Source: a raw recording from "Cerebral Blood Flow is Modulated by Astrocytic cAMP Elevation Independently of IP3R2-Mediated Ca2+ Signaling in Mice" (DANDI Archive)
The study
Astrocytes wrap the brain's blood vessels. The authors ask whether a rise in astrocyte cAMP changes vessel diameter, and whether this needs calcium release through IP3R2. bPAC, a bacterial enzyme that makes cAMP under blue light, was expressed in mouse cortical astrocytes by AAV.

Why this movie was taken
It is one of a set of recordings in IP3R2 wild-type and knockout mice given the same light pulse. This is a wild-type female, 15 weeks, awake; somatosensory cortex seen from above with a one-photon macroscope. Albumin-mScarlet labels blood plasma, so vessels are bright; neither cAMP nor calcium is shown. Left: fluorescence. Right: smoothed brightness change from the first 14 s (grey none, white brighter, black dimmer; -5% to +5%). Bright lines along both walls mean widening, dark lines narrowing; one bright and one dark wall means movement. Clip 0 to 89.4 s, 150 frames, 0.6 s apart, each averaging 3 raw frames; an excerpt of a longer recording. Blue light 14.2 to 15.2 s; its leak into the camera can dim all vessels. Sideways shifts were corrected and broad brightness changes divided out; slow, even brightening may reflect bleaching. Scale not recorded.

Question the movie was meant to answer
Does the diameter of surface vessels change after the blue-light pulse and, if so, which vessels, in which direction, when and for how long?

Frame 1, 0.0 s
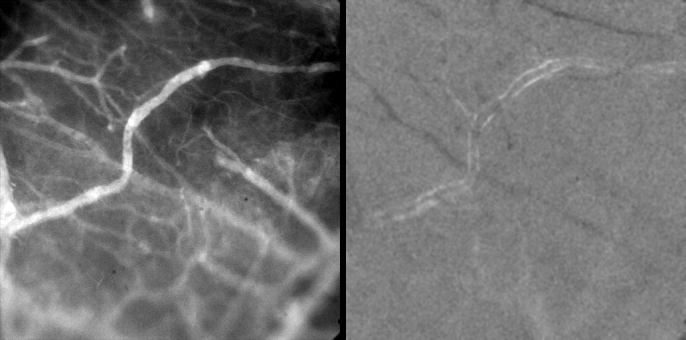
The brain surface here carries a network of pial vessels whose plasma is filled with albumin-mScarlet, so each bright band reports the lumen rather than the wall. The long, sharply outlined vessel that bends across the field and passes over broader, blurrier ones is probably an artery; the broad, diffuse vessels are probably veins. Arteries are ringed by smooth muscle, which sets their calibre through actomyosin tone, whereas veins have little muscle and change more passively. Astrocytes, unseen here, cover penetrating vessels and the brain surface with endfeet, and in other work they release signals that can relax or constrict smooth muscle. The blue pulse at 14.2 s should make bPAC raise astrocyte cAMP, testing whether that alone shifts vessel tone when IP3R2 is intact.

No light has been given yet, but the system is not static. The presumed artery is momentarily wider than its own 14 s average, with bright lines along both walls over much of its length, while the presumed veins show no such pairs and only faint dimming along some. In an awake mouse this is probably spontaneous vasomotion or a response to arousal or movement. Any light response must therefore exceed or outlast such swings.

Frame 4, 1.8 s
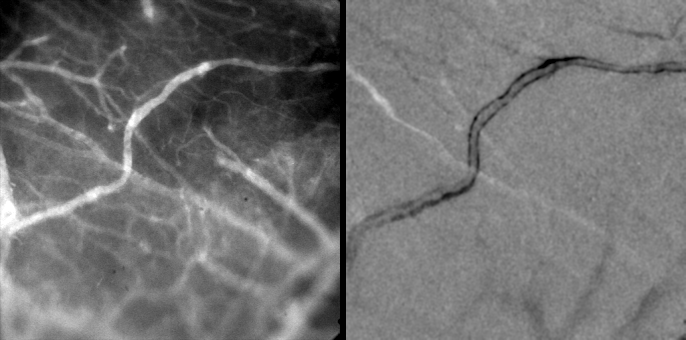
The presumed artery has swung from wider to narrower than its 14 s average in little over a second, as smooth muscle around it probably contracts. Dark lines appear along both walls at 1.2 s and deepen by 1.8 s over nearly its whole visible length, so narrowing outweighs any shift, although one wall is darker at the upper bend. Such near-simultaneous change suggests a shared drive, perhaps arousal-linked noradrenaline or electrically coupled muscle; a pressure change with body movement is also possible. Blue light is still 12 s away, so bPAC activation cannot be the cause.

The vessel crossing beneath the artery behaves differently. A single bright streak enters one end and lengthens past the crossing, replacing earlier dimming. This is probably a plasma-rich, red-cell-poor stream carried by venous flow rather than dilation. The venous dimming noted earlier was therefore probably passing red-cell-rich blood, not a calibre change.

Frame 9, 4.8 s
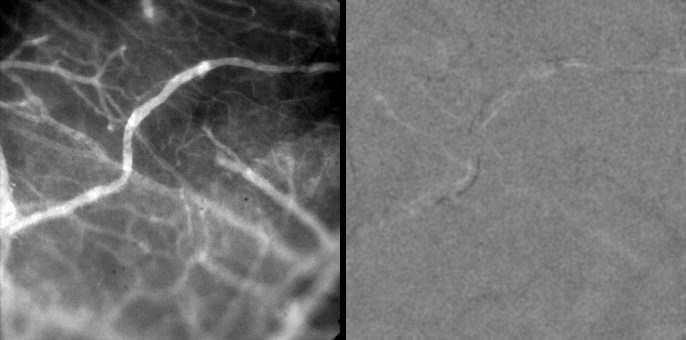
The presumed artery relaxes back to about its 14 s average calibre, completing a spontaneous constriction of about three seconds before any light. Recovery is not uniform. One short segment just above the upper bend, where thin vessels cross beneath, loses its dark wall lines first, at 2.4 s, and is slightly wider and brighter than average by 3.0 s, while the artery on either side stays narrowed. Smooth muscle there probably let go earlier, although blood content in the crossing vessels or focus could add to the brightening. Elsewhere the narrowing eases, deepens slightly at 3.6 s, then clears quickly by 4.8 s. The weak bright and dark lines left on opposite walls suggest a small displacement. A drive shared along the artery can therefore be modified locally.

In the vessel beneath, the bright streak moves on past the crossing by 2.4 s and is gone by 3.0 s; another enters at 4.2 s. This travel and recurrence support passing plasma-rich blood rather than dilation.

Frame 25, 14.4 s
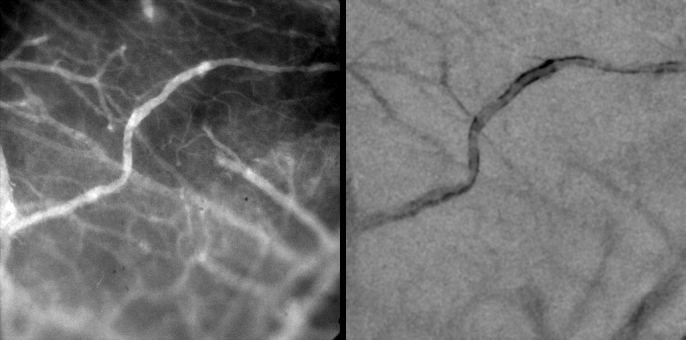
The presumed artery keeps swinging between wider and narrower states, and enters the light pulse already narrowed. Both walls are bright at 6.6 and 9.6 s, with weak, one-sided dimming at 7.8 s and clearer paired dark lines at 11.4 s. Swings a few seconds long overlap the fast end of vasomotion in awake mouse cortex, 0.05 to 0.25 Hz [PMC12361817], and small body movements also drive such changes [PMC8802326]. At 9.6 s many other vessels brighten and some branches show bright-dark pairs, so brain movement or focus may exaggerate the widening. Control also stays local: the stretch between the two bends barely narrows at 11.4 s, and at 12.6 s it is wide while part of the stretch above is dim. The vessel beneath carries alternating dark and bright streaks, still consistent with uneven red-cell content.

At 13.8 s, still before the light, paired dark lines run along nearly the whole artery, about 7% narrower than average, so its muscle has probably contracted. At 14.4 s the blue light is on and leak dims its lumen and other vessels, but it remains about 6% narrow. This narrowing began before the pulse, so bPAC did not cause it.

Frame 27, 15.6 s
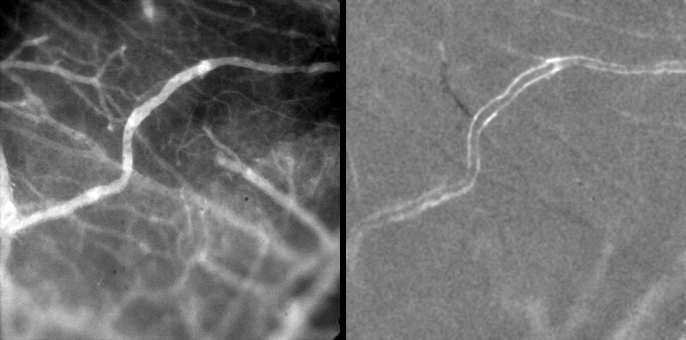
The presumed artery reverses from narrow to wide along almost its whole visible length just after the blue pulse, so its smooth muscle is probably relaxing. It was about 6% narrow at 14.4 s, is already slightly wide at 15.0 s and is about 8% wide at 15.6 s, when both walls are bright and the lumen between them is near baseline. No swing before the light rose this far so fast, which favours a response to the pulse, although part is rebound from the narrowing that preceded it.

The cause is still open. In neurons, cAMP-gated current peaked about 1.2 s after a brief bPAC flash [PMC8522238], but an astrocyte signal must still reach and relax muscle. Blue light alone relaxes arteriolar muscle in naive mice [PMC5290324], and arousal at the flash is possible. A brief dilation at about the same moment also occurs in knockout recordings of this set, so such a response need not require IP3R2.

A thin vessel meeting the artery at its upper bend stays dark after the light ends, so leak cannot explain it; it is probably carrying red-cell-rich blood. The broad, blurred vessels brighten diffusely without paired walls, giving no clear sign of dilation.

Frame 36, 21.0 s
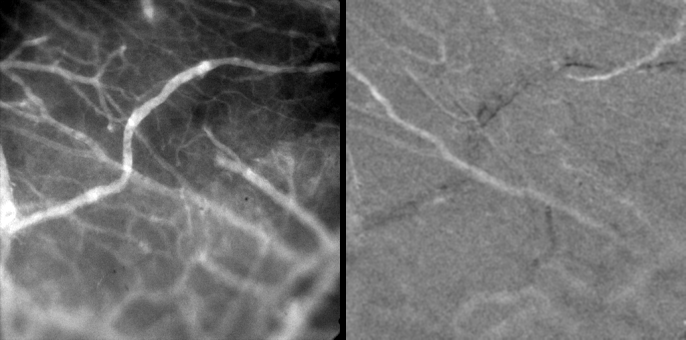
The presumed artery loses its first post-light widening, then builds a larger one that also fails to hold. Its paired bright wall lines are gone by 16.8 s, return at 17.4 s and strengthen to a peak at 19.8 s, about 12% wider than average and twice the largest widening before the light. By 21.0 s they have vanished, with parts of the lumen slightly dim. Muscle relaxation could drive the slow rebuild, and a delayed cAMP signal is possible, as is arousal. The loss, about 10% within 0.6 s, is faster than expected for muscle alone: directly driven pial arterioles in awake mice narrow by about 6.5% averaged over 1 to 5 s [PMC9481242]. A pressure swing, body movement or focus change therefore probably contributes.

The dark signal in the thin vessel joins another thin vessel's, passes under the artery by 16.8 s and runs far beyond by 17.4 s. This looks like red-cell-rich blood in converging venules. Their upstream ends turn bright by 20.4–21.0 s, as plasma-richer blood probably follows. At 21.0 s the broader vessel beneath carries another long bright streak, again without paired walls.

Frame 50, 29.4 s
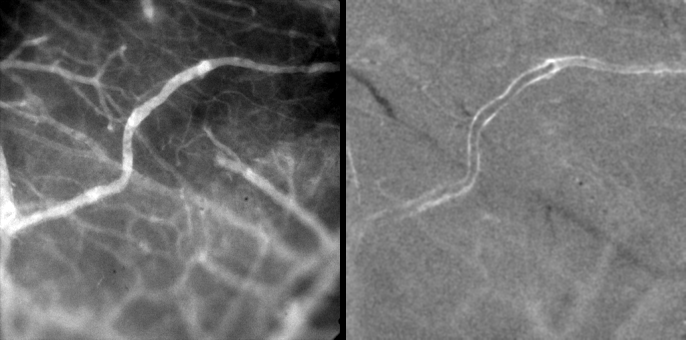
The presumed artery swings through both extremes, so no sustained dilation has followed the light. By 21.6 to 22.2 s, about 7 s after the pulse, both walls are dark along nearly its whole visible length and it is about 7% narrow, so its muscle has probably contracted. Some broad, blurred vessels dim diffusely at the same moment, so a pressure or movement component remains possible. The narrowing clears briefly at 23.4 s but returns more weakly at 24.0 to 24.6 s, when paired dark lines mark the artery again. From 25.2 to 28.2 s it stays near or slightly above its pre-light average, with a faintly dim lumen above the lower bend. By 29.4 s paired bright walls show renewed widening along most of it, again too coordinated for isolated local control. A slow astrocyte signal could contribute, but arousal could do the same, so this widening must last or recur to count as a response.

The converging venules carry plasma-richer blood past the artery at 24.0 s, then red-cell-rich blood at 25.2 s. The broader vessel beneath likewise turns bright at 28.2 s and dim at 29.4 s, still reporting blood content rather than calibre.

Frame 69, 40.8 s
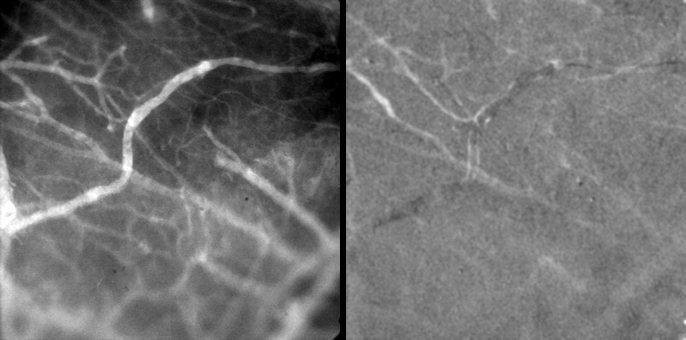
The presumed artery now spends more time wide than narrow, about 15 to 24 s after the light, but its smooth muscle does not hold a steady relaxed state. Paired bright walls weaken somewhat at 31.2 s, strengthen along most of the artery to 33.6 s, when it is about 10% wide, and are gone by 34.8 s, when a few stretches of wall are slightly dark. They rebuild over about 3 s and peak at 37.8 to 38.4 s, about 15% wide, then collapse by 39.6 s. Raised astrocyte cAMP could be biasing the muscle toward relaxation, but repeated arousal or movement could do the same. At 37.2 s the surrounding tissue looks shifted, but the widening goes on growing after that shift fades, so displacement alone does not explain it.

By 40.8 s weak paired bright walls remain between the bends, while the stretch above has one bright and one dim wall, suggesting displacement, and the far part below the lower bend is slightly narrow. Local tone or focus probably differs along the vessel.

The venules turn dark at 34.8 s and some brighten again by 39.0 s, still reporting changing red-cell content.

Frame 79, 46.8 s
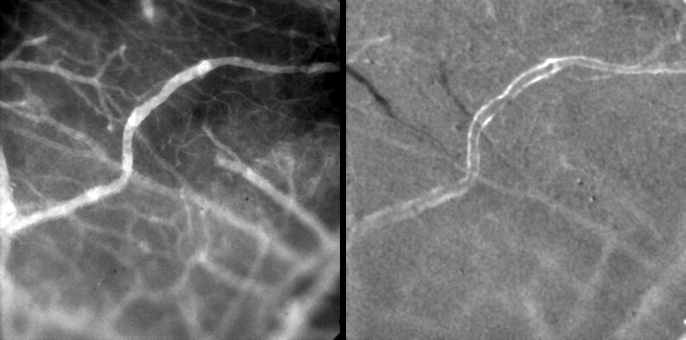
The presumed artery still does not hold one calibre half a minute after the light: it narrows for about a second, then reopens along nearly its whole visible length. Paired bright walls above the lower bend at 42.0 s give way by 42.6 s to dark wall lines along much of the artery, about 4% narrow through 43.2 s. That flip, about 7% within 0.6 s, is faster than muscle contraction alone normally allows, so a pressure pulse or body movement probably contributes. The vessel beneath stays bright then, so this is not general dimming.

Reopening starts just as abruptly: bright walls return between the bends and in patches above by 43.8 s. They weaken at 45.0 s, then strengthen more slowly to 46.8 s, when the stretch below the lower bend joins. This later build-up fits relaxing muscle, and raised astrocyte cAMP could favour it, but arousal remains possible. Broad, blurred vessels also brighten diffusely, without clear paired walls, so pressure or focus may exaggerate the peak.

Red-cell-richer blood probably replaces the plasma-rich streak upstream in the vessel beneath from 43.8 s, and darkens one converging venule by 46.8 s.

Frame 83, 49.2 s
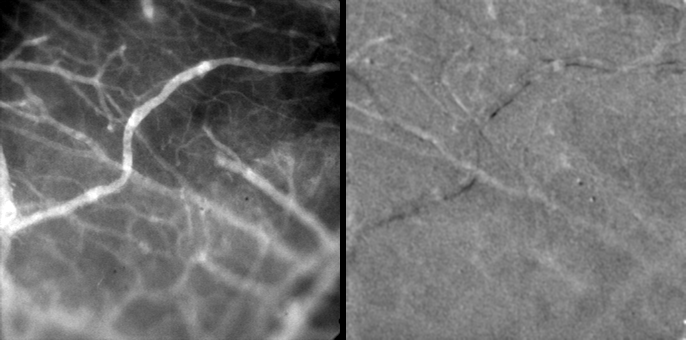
The presumed artery reaches another wide peak, then loses it abruptly, about 34 s after the light. Both walls stay strongly bright from 46.8 to 48.0 s, including below the lower bend, about 11% wide at the peak, after building over some two seconds. By 48.6 s only weak brightness remains, mostly above the lower bend. At 49.2 s dark lines, largely along one wall, mark the upper stretch and the part below the lower bend, fitting mild narrowing plus displacement.

Slow opening and rapid loss recur here. Raised astrocyte cAMP could favour relaxation, but it should not end this suddenly; arousal-driven contraction, a pressure drop or body movement probably does. Broad, blurred vessels lose their diffuse brightness at the same step. That supports pressure or focus contributing, unless those vessels are out-of-focus arterial branches changing calibre with it.

Plasma-richer blood probably replaces red-cell-rich blood in the converging venules by 48.6 s, and fills the vessel beneath past the crossing at 49.2 s.

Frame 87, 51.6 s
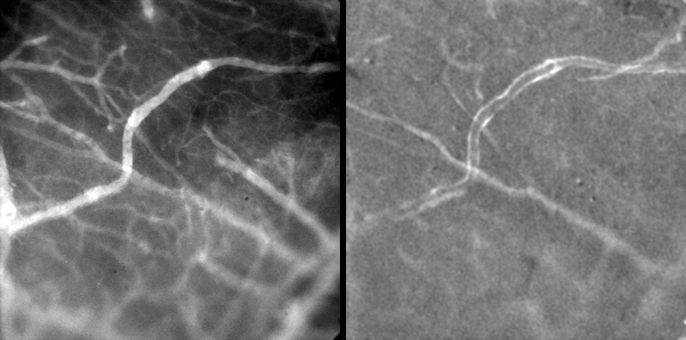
The presumed artery reopens along nearly its whole visible length, 35 to 36 s after the light ended, so its smooth muscle is probably relaxing again. Parts of the stretch above the lower bend remain slightly narrowed until 50.4 s. Paired bright walls emerge at 51.0 s above and between the bends, then strengthen and extend below the lower bend by 51.6 s. The lumen between them stays near baseline and the broad veins brighten little, so real widening fits better than a focus change or general brightening. This opening takes only about 1.2 s, so the slow-opening, rapid-loss pattern noted earlier is not a rule. Repeated strong widening is compatible with raised astrocyte cAMP, but such speed still suggests arousal or a pressure pulse too.

Plasma-richer blood probably advances through a converging venule: it reaches the artery at 50.4 s, while the far side is still dark, and brightens that side by 51.0 s. Another streak moves down the vessel beneath and passes the crossing by 51.6 s.

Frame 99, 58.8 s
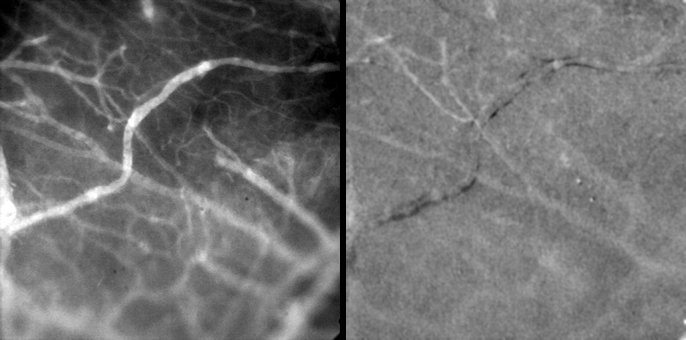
The presumed artery goes through another full cycle, widening along its whole visible length and then narrowing, so its smooth muscle still settles at no steady tone about 40 s after the light. The earlier widening stays modest to 53.4 s and fades by 54.0 s, soonest below the lower bend. Paired bright walls strengthen again from 54.6 s and peak at 56.4 s, about 14% wide, reaching well below that bend. The lumen stays near baseline, supporting dilation, although the most blurred vessels brighten in step. Loss comes in stages: it eases to a plateau at 57.6 to 58.2 s, a pace that fits muscle regaining tone, then drops about 8% within 0.6 s to dark wall lines at 58.8 s, again suggesting pressure or movement. The segment between the bends narrows little at that moment.

Raised astrocyte cAMP could be enlarging these dilations, but it would not readily explain reversal within seconds; arousal-linked swings probably still dominate.

Plasma-richer blood brightens the converging venules up to the artery at 57.6 s and extends beyond it by 58.8 s, while the artery narrows, so flow content there changes separately from arterial calibre.

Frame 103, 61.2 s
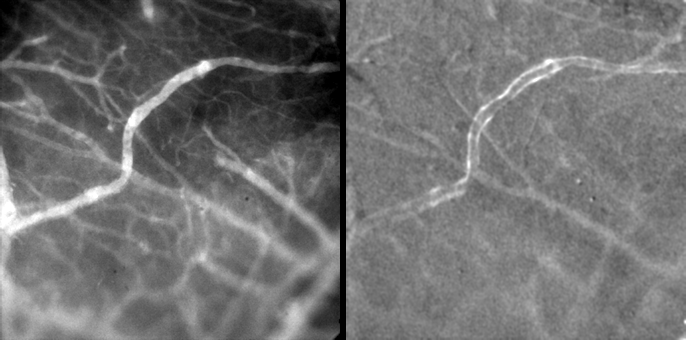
The presumed artery reaches another narrowing, about 6%, then reopens along nearly its whole visible length, 44 to 46 s after the light. Smooth muscle contraction probably continues to 59.4 s, when dark wall lines deepen above and below the two bends. The segment between the bends narrows too, although its dark lines are weaker and partly one-sided, so displacement may contribute.

By 60.0 s that segment and the stretch above are already wider than average, while the far part below the lower bend lags slightly narrow; it opens by 60.6 s and all strengthen to 61.2 s. The first flip, about 8% within 0.6 s, is probably too fast for muscle relaxation alone, so a pressure pulse or body movement may start it, with relaxation adding the later growth. A rebound from constriction argues against a steady cAMP-driven dilation.

Plasma-richer blood probably clears from the converging venules upstream by 61.2 s, as the vessel beneath brightens past the crossing.

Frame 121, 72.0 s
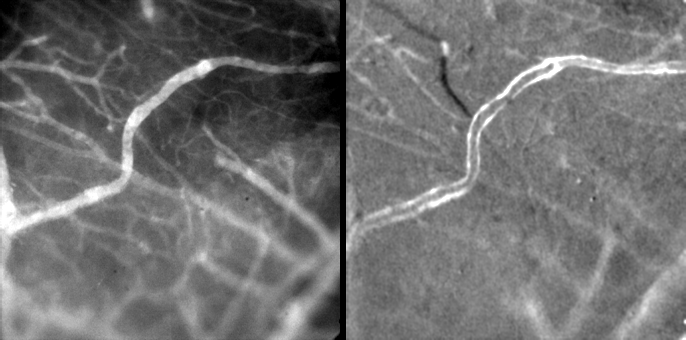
The presumed artery now favours its wide state, about 46 to 57 s after the light ended, so its smooth muscle is probably relaxing more fully. Both walls strengthen by 63.0 s along nearly its whole visible length, but at 64.8 s the widening is gone, leaving only faint, patchy dark lines. Paired bright walls return by 66.6 s, peak near 67.8 s, ease at 69.0 s without closing, and are strongest at 72.0 s, including below the lower bend. The artery is then about 17% wider than its pre-light average, its largest calibre so far, and the lumen stays nearer baseline, supporting dilation. Raised astrocyte cAMP could bias the muscle this way, but the drop at 64.8 s shows that arousal, movement or pressure can still override it. Broad, blurred vessels also brighten diffusely at 63.0 and 72.0 s without paired walls, so passive filling, focus or out-of-focus arterial branches may contribute.

Plasma-richer blood brightens the converging venules and vessel beneath at 66.6 s. By 72.0 s, a dense red-cell-rich column probably fills one thin venule up to the artery, with a short plasma-rich gap just upstream.

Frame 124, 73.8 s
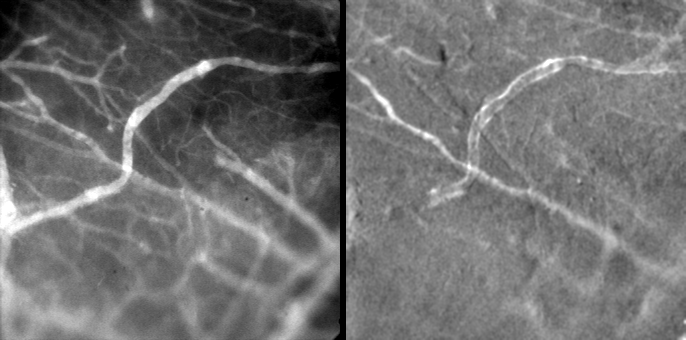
The presumed artery holds its wide state through 72.6 s, then loses about 8% of its width within 0.6 s, as its smooth muscle probably regains tone while a falling pressure or movement effect adds speed. Both walls remain bright but weaker above and between the bends at 73.2 to 73.8 s. Below the lower bend, only a short stretch near it stays bright and the rest is back near baseline, so this segment again loses its widening first. About 58 s after the light, dilation is reduced rather than sustained.

Flow in the venules changes at the same step. The red-cell-rich column and its plasma gap barely move from 72.0 to 72.6 s, suggesting a brief stall while the artery is at its widest and the blurred vessels are diffusely bright. By 73.2 s the column has largely cleared as both fall back, so raised venous pressure, perhaps during body movement, may have slowed outflow; pressure itself is not shown. Plasma-rich blood then enters the vessel beneath and runs well past the crossing by 73.8 s.

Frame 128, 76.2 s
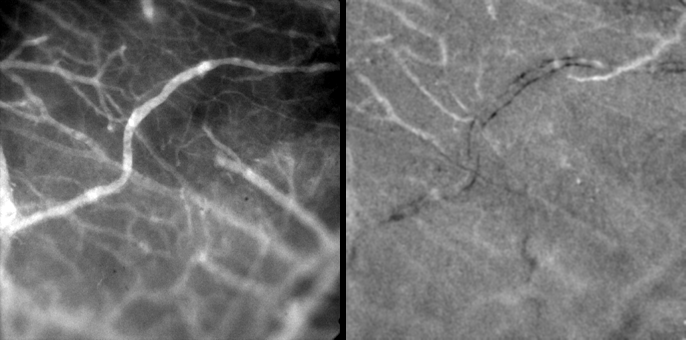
The presumed artery passes from wide to narrow again about a minute after the light ended, so its smooth muscle is probably contracting and no lasting dilation has been set. The partial narrowing at 73.8 s did not simply continue: paired bright walls strengthen slightly at 74.4 s and largely persist to 75.0 s. They mostly fade by 75.6 s and give way to paired dark lines above the bends at 76.2 s. A short piece of one wall near the upper bend darkens first, at 75.0 s. Below the lower bend, the part beside it stays slightly bright until 75.6 s while the part farther along narrows by 76.2 s, showing local differences in tone. Reversal within 1.2 s still suggests arousal, pressure or movement acting over any cAMP effect.

Plasma-richer blood probably clears from the vessel beneath by 75.6 s, while fresh streaks brighten the converging venules and a vein beside the artery's upper stretch. These vessels brighten as the artery narrows, which argues against general dimming.

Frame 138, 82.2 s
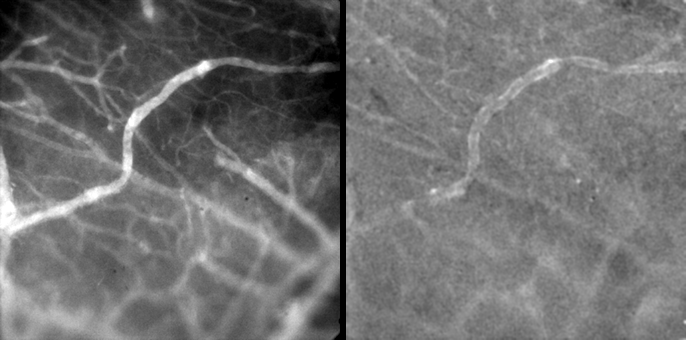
The presumed artery goes through a deep narrowing, a shallower one and then a reopening, 61 to 67 s after the light ended, so its smooth muscle is not held relaxed. Contraction probably peaks at 76.8 s, about 8% narrow, when strong paired dark lines run along nearly its whole visible length, including between the bends; it begins to ease at 77.4 s. By 78.0 s most of those lines are gone and a short stretch at the far end above the bends is already bright. That 0.6 s release, about 8%, again suggests pressure or movement adding to muscle relaxation.

The artery then stays near average, slightly narrowed below the lower bend, until dark walls return at 81.0 s, about 5% narrow. By 82.2 s it is modestly wide, but the lumen brightens almost as much as the walls, so blood content or focus contributes. Narrowing as deep as any since the light is hard to explain by steady cAMP-driven dilation, although cAMP could still enlarge the rebounds.

The vessel beneath carries a bright plasma-rich streak far past the crossing at 77.4 s, mostly cleared by 78.0 s. The vein beside the artery's upper stretch loses its own streak by 82.2 s.

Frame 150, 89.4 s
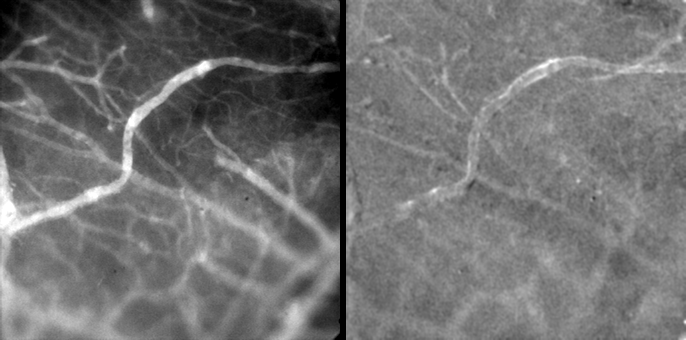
The presumed artery opens into a moderate wide state about 70 s after the light ended, so its smooth muscle probably relaxes but again does not hold. Slight widening at 82.8 s is lost by 83.4 s; paired bright walls then extend below the lower bend by 84.6 s and peak at 85.2 s, about 11% wide, with the lumen nearer baseline. They weaken by 86.4 s and partly recover at 87.6 s. By 88.2 s one-sided dark lines suggest displacement with little widening left, the artery is slightly narrow at 88.8 s, and at 89.4 s it is about 4% wide. The rise over about 2 s fits muscle tone better than the 0.6 s flips do.

Plasma-rich blood fills the converging venules and the vessel beneath at 83.4 s. By 84.6 s a red-cell-rich column follows through one venule and under the artery.

Overall, wide states were larger and more frequent after the light, most of all from 60 to 75 s, compatible with cAMP favouring dilation, but deep narrowings interrupt them and in the last 15 s average calibre is back close to its pre-light value. Arousal or a change of state remains possible, and this animal alone cannot test the need for IP3R2.

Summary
Smooth muscle around the presumed pial artery sets its calibre, while the veins and venules in focus mainly report changing blood content. In other work, astrocyte endfeet release signals that relax or constrict such muscle; here neither cAMP nor calcium is visible. The artery was already unsteady before the light, between about 9% narrower and 6% wider than average, and it was narrowing again at 13.8 s, just before the pulse. After the pulse it reversed to about 8% wide along nearly its whole visible length at 15.6 s, lost this by 16.8 s, and reached 12% at 19.8 s. It narrowed at 21.6–22.2 s, then widened repeatedly, most clearly at 37.8, 47.4, 56.4, 63.0, 67.8 and 72.0 s, when it was about 17% wide. Narrowings interrupted these, notably at 42.6, 59.4 and 76.8 s, and in the last 15 s average calibre was close to baseline. Raised cAMP could favour relaxation, but arousal, body movement or pressure probably drives many swings, especially reversals within 0.6 s. Meanwhile, plasma-rich and red-cell-rich blood passed alternately through the venules and the vessel beneath the artery.

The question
The movie answers this partly. The presumed artery changes diameter after the light in two ways. First, it goes from about 6% narrow at 14.4 s to 8% wide at 15.6 s, a rise faster and larger than any before the light, gone by 16.8 s; part is rebound from the narrowing already present. Four of five other recordings in the set also widen within about 2 s of the pulse, weakly in the same mouse and strongly in two knockout recordings that appear to show one vessel field. So this early response is probably tied to the light and does not need IP3R2, but it may not come from cAMP: blue light alone relaxes arteriolar muscle in naive mice [PMC5290324], and a flash can arouse the animal. Second, average width rises later, to about 5% from 30 to 60 s and 9% from 60 to 75 s, then falls to about 1%. No other recording shows so large a late rise, including another from the same mouse, so a spontaneous change of state is as likely as cAMP. In neurons the cAMP signal from a brief bPAC flash halved in about 10 s [PMC8522238], so a cAMP origin would need slower downstream steps. Its return toward baseline argues against simple drift. The veins in focus show no convincing paired-wall change. The 14 s baseline is short, and no recording without light or without bPAC was available, so neither cAMP as cause nor the part played by IP3R2 is established.

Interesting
1. The artery's segments change together, within the 0.6 s frame spacing, but not equally. A short piece just above the upper bend let go first at 2.4–3.0 s, and the far part below the lower bend lost its widening first at 52.2 and 73.2 s. This could reflect local muscle tone or stiffness. I am fairly sure of the shared timing, less of the local causes, since focus may differ. Faster imaging of diameter and muscle calcium would test it.

2. Bright and dark blood columns travel through the venules, and one dark column with its plasma gap barely moves from 72.0 to 72.6 s, when the artery is widest. This could mean uneven red-cell delivery and a brief outflow stall. I am fairly sure that content varies, but unsure of the stall. Labelled red cells and faster imaging would test it.

3. The most blurred vessels brighten and dim in step with the artery, with no measurable delay, whereas the sharper veins do not, and the artery often opens over seconds but narrows within 0.6 s. The blurred vessels may be out-of-focus arterial branches, or veins filled by the same pressure changes. I am confident of the coupling, not of their identity; refocusing on them, with pupil, movement and blood pressure records, would separate these.

